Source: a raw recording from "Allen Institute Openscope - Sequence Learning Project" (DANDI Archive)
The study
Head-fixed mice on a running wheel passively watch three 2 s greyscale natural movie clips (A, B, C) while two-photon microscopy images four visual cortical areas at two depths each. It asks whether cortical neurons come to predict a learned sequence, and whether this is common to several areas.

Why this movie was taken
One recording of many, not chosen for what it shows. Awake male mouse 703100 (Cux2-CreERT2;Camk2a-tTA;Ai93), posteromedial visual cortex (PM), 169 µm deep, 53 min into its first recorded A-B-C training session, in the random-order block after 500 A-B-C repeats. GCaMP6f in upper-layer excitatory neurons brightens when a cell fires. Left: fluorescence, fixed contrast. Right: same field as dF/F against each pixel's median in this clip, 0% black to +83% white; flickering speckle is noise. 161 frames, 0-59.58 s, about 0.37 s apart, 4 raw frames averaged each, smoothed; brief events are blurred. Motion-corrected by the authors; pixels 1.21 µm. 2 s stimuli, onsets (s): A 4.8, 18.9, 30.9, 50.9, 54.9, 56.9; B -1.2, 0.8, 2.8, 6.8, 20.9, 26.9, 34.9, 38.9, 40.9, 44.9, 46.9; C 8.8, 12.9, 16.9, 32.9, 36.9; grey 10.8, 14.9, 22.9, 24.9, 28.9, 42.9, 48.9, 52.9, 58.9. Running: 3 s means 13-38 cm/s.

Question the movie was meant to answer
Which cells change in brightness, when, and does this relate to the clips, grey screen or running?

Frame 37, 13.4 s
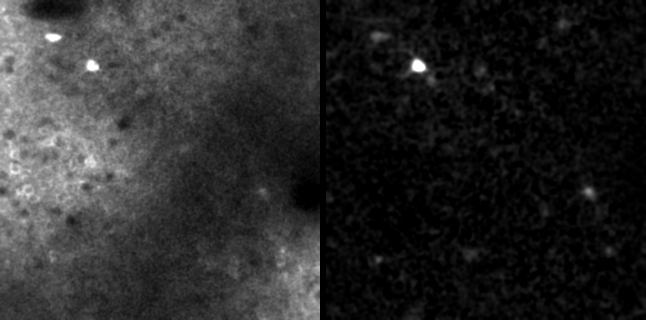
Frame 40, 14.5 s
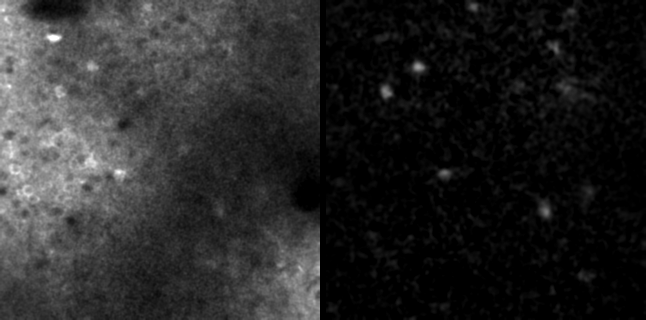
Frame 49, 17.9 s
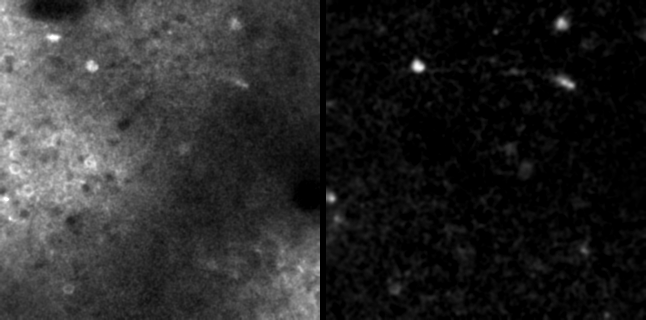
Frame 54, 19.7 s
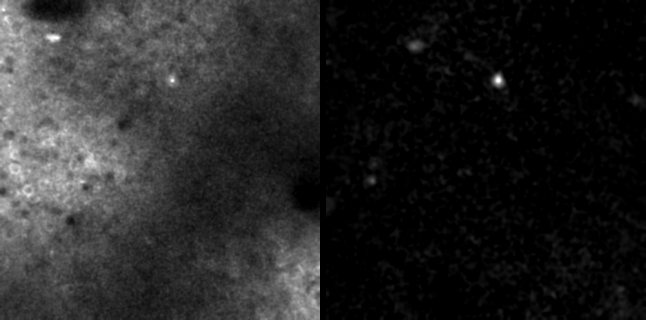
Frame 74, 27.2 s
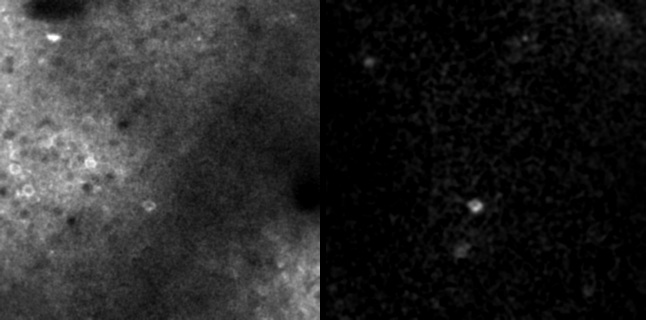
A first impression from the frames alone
A tiny punctum, sometimes a pair, recurs late in grey periods. Seen: what looks like the same compact spot, much smaller than a soma, lights at 11.9, 16.8, 23.8, 43.9 and 54.4 s. A second punctum beside it is clear at 43.9 and 54.4 s. All five moments fall 0.9-1.9 s into grey, after C, after B and after A. I do not see it in the sheet frames under clips, and it is missing at 30.5 s (late grey) and at 59.6 s (0.7 s into grey). The notes do not describe it. Unlike the grey-active upper-left soma, it also lights in both greys that followed C. Inference: it could be boutons of a labelled axon, perhaps from another Cux2-expressing area, or a dendrite in cross-section, carrying a slow grey or stimulus-absence signal. Only sampled frames were compared, and positions were matched by eye.

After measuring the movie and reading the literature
A tiny bright dot fires during grey screens
In one minute of recording from one mouse's visual cortex, a fluorescent dot far smaller than a cell body lit up about a second into six of eight complete blank grey screens and began no clear flash in 21 complete film clips, but it was not found again in the same mouse four days later.

What is missing comes first. The spot was not found in four greys of the same mouse four days later, where the site registers only moderately (r 0.39-0.59). The full random block and pupil were not available. Everything below is one spot, one minute, eight complete greys.

The first reader's dot is real. At (67,148) a spot 3-4 px wide, far smaller than a soma, flashes in one place. Reading every frame gives six of eight greys, including one the reader missed, and no flash beginning in 21 complete clips. It starts 0.74-1.47 s into grey, after A, B, C or grey. It misses 28.9 and 48.9 s. Because it was picked by eye, I tested it against the field. Its T of 4.64 passes the 99th percentile of field-wide maxima, while its raw difference fails the 95th. Among 79 repeatedly active sites, a shuffle gives any site such a record in 0.02% of cases.

Could processing have made it? Smoothing can shape noise into dots, but five of six events last two or more frames, which come from separate raw frames. Four-frame averaging blurs onsets by about 0.4 s. The spot is in the left panel, so the median-based dF/F did not create it; display clipping in five frames makes its amplitude a lower bound. The one-minute excerpt could exaggerate exclusivity. Residual shifts, neuropil, whole-field brightness and coarse running do not follow it.

'A pair' misleads. P2 fires in two of eight greys, once 1.1 s before P1, and in P1-alone events it is no higher than in other grey frames (z 0.48 against 0.58). Boutons of one axon would be expected to share events (established knowledge), so these are probably separate processes. P1 and the grey-active soma above also differ in which greys they mark.

The next-day movie without grey is mostly quiet at the site (z at most 3.8 against 7.5). A nearby pixel, however, reached 4.7 under C, which weakens strict exclusivity.

The best reading, an inference, is a process of an excitatory neuron preferring a blank screen. Grey behaves here like a fourth stimulus: four sites are exclusive to it, and 4 to 11 to each clip. Such cells are known: in V1 layer 2/3, 9-10% were grey-selective, and STIM-OFF neurons form a larger fraction in higher visual areas. What I did not find in print is this in one subcellular punctum in PM, a small addition. Local or long-range origin cannot be told. The decisive test is the full random block with pupil.

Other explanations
1. P1 and P2 as boutons of one axon: about 5%. Against: each fires strongly without the other. For: both fire in the same two greys and overlap at 43.9 and 54.4 s.
2. P1 as a process of the upper-left grey soma: about 5%. Against: P1 fires in two greys where the soma stays at z 3 or less (10.8, 14.9 s), and the soma fires at 48.9 and 58.9 s without P1. For: r 0.48, shared activity in 4 greys.
3. Sparse process coinciding with grey by chance: about 10%. For: only eight greys, one minute, no recurrence. Against: field-wide count shuffle 0.02%.
4. Residual motion, neuropil, focus or brightness: under 3%.
5. Pupil, arousal or fine running changes at grey: about 10%, could not be tested; 3 s running means show r -0.2.
6. Offset response to the previous clip: fits five events, not the one 1.17 s into the second of two consecutive greys, over 3 s after the last clip; delayed rebound cannot be excluded.

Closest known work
PMC10849505 (opened passages), nearest: two-photon layer 2/3 V1, passive sequence learning; 9.4% (day 0) and 10.3% (day 5) of cells grey-selective, one group peaking about 300 ms after grey onset, another ramping to the end of an 800 ms grey. Same: passive mice, superficial cortex, grey-preferring cells. Differs: cells in V1, gratings, short greys.
PMC12094227 (opened passages): spiking STIM-OFF clusters, pyramidal cells included, raised between images, not image-specific, a larger fraction in higher visual areas than V1. Differs: electrophysiology, task, no subcellular signal.
PMC5792425 (opened passages): L2/3 boutons followed structurally, activity measured in cells; no grey response in the passages read.
PMC8918919 (search opening only): feature tuning of LPN axons in V1.
Left as new: one grey-linked subcellular punctum in PM with timing different from a nearby grey soma and punctum.

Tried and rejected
Residual motion, neuropil, global light and coarse running as causes; no repeated frames. P1 and P2 as a co-active pair. P1 as a process of the grey soma. A visible linking fibre: the P1-event average shows P1, weak P2 and a faint soma at (57,116) only. A C-active punctum in 646 at (63,147), seen under three C clips: about 3 px from P1's registered place (60.2,145.5), probably another structure but not proven. Recurrence in 662: not found.

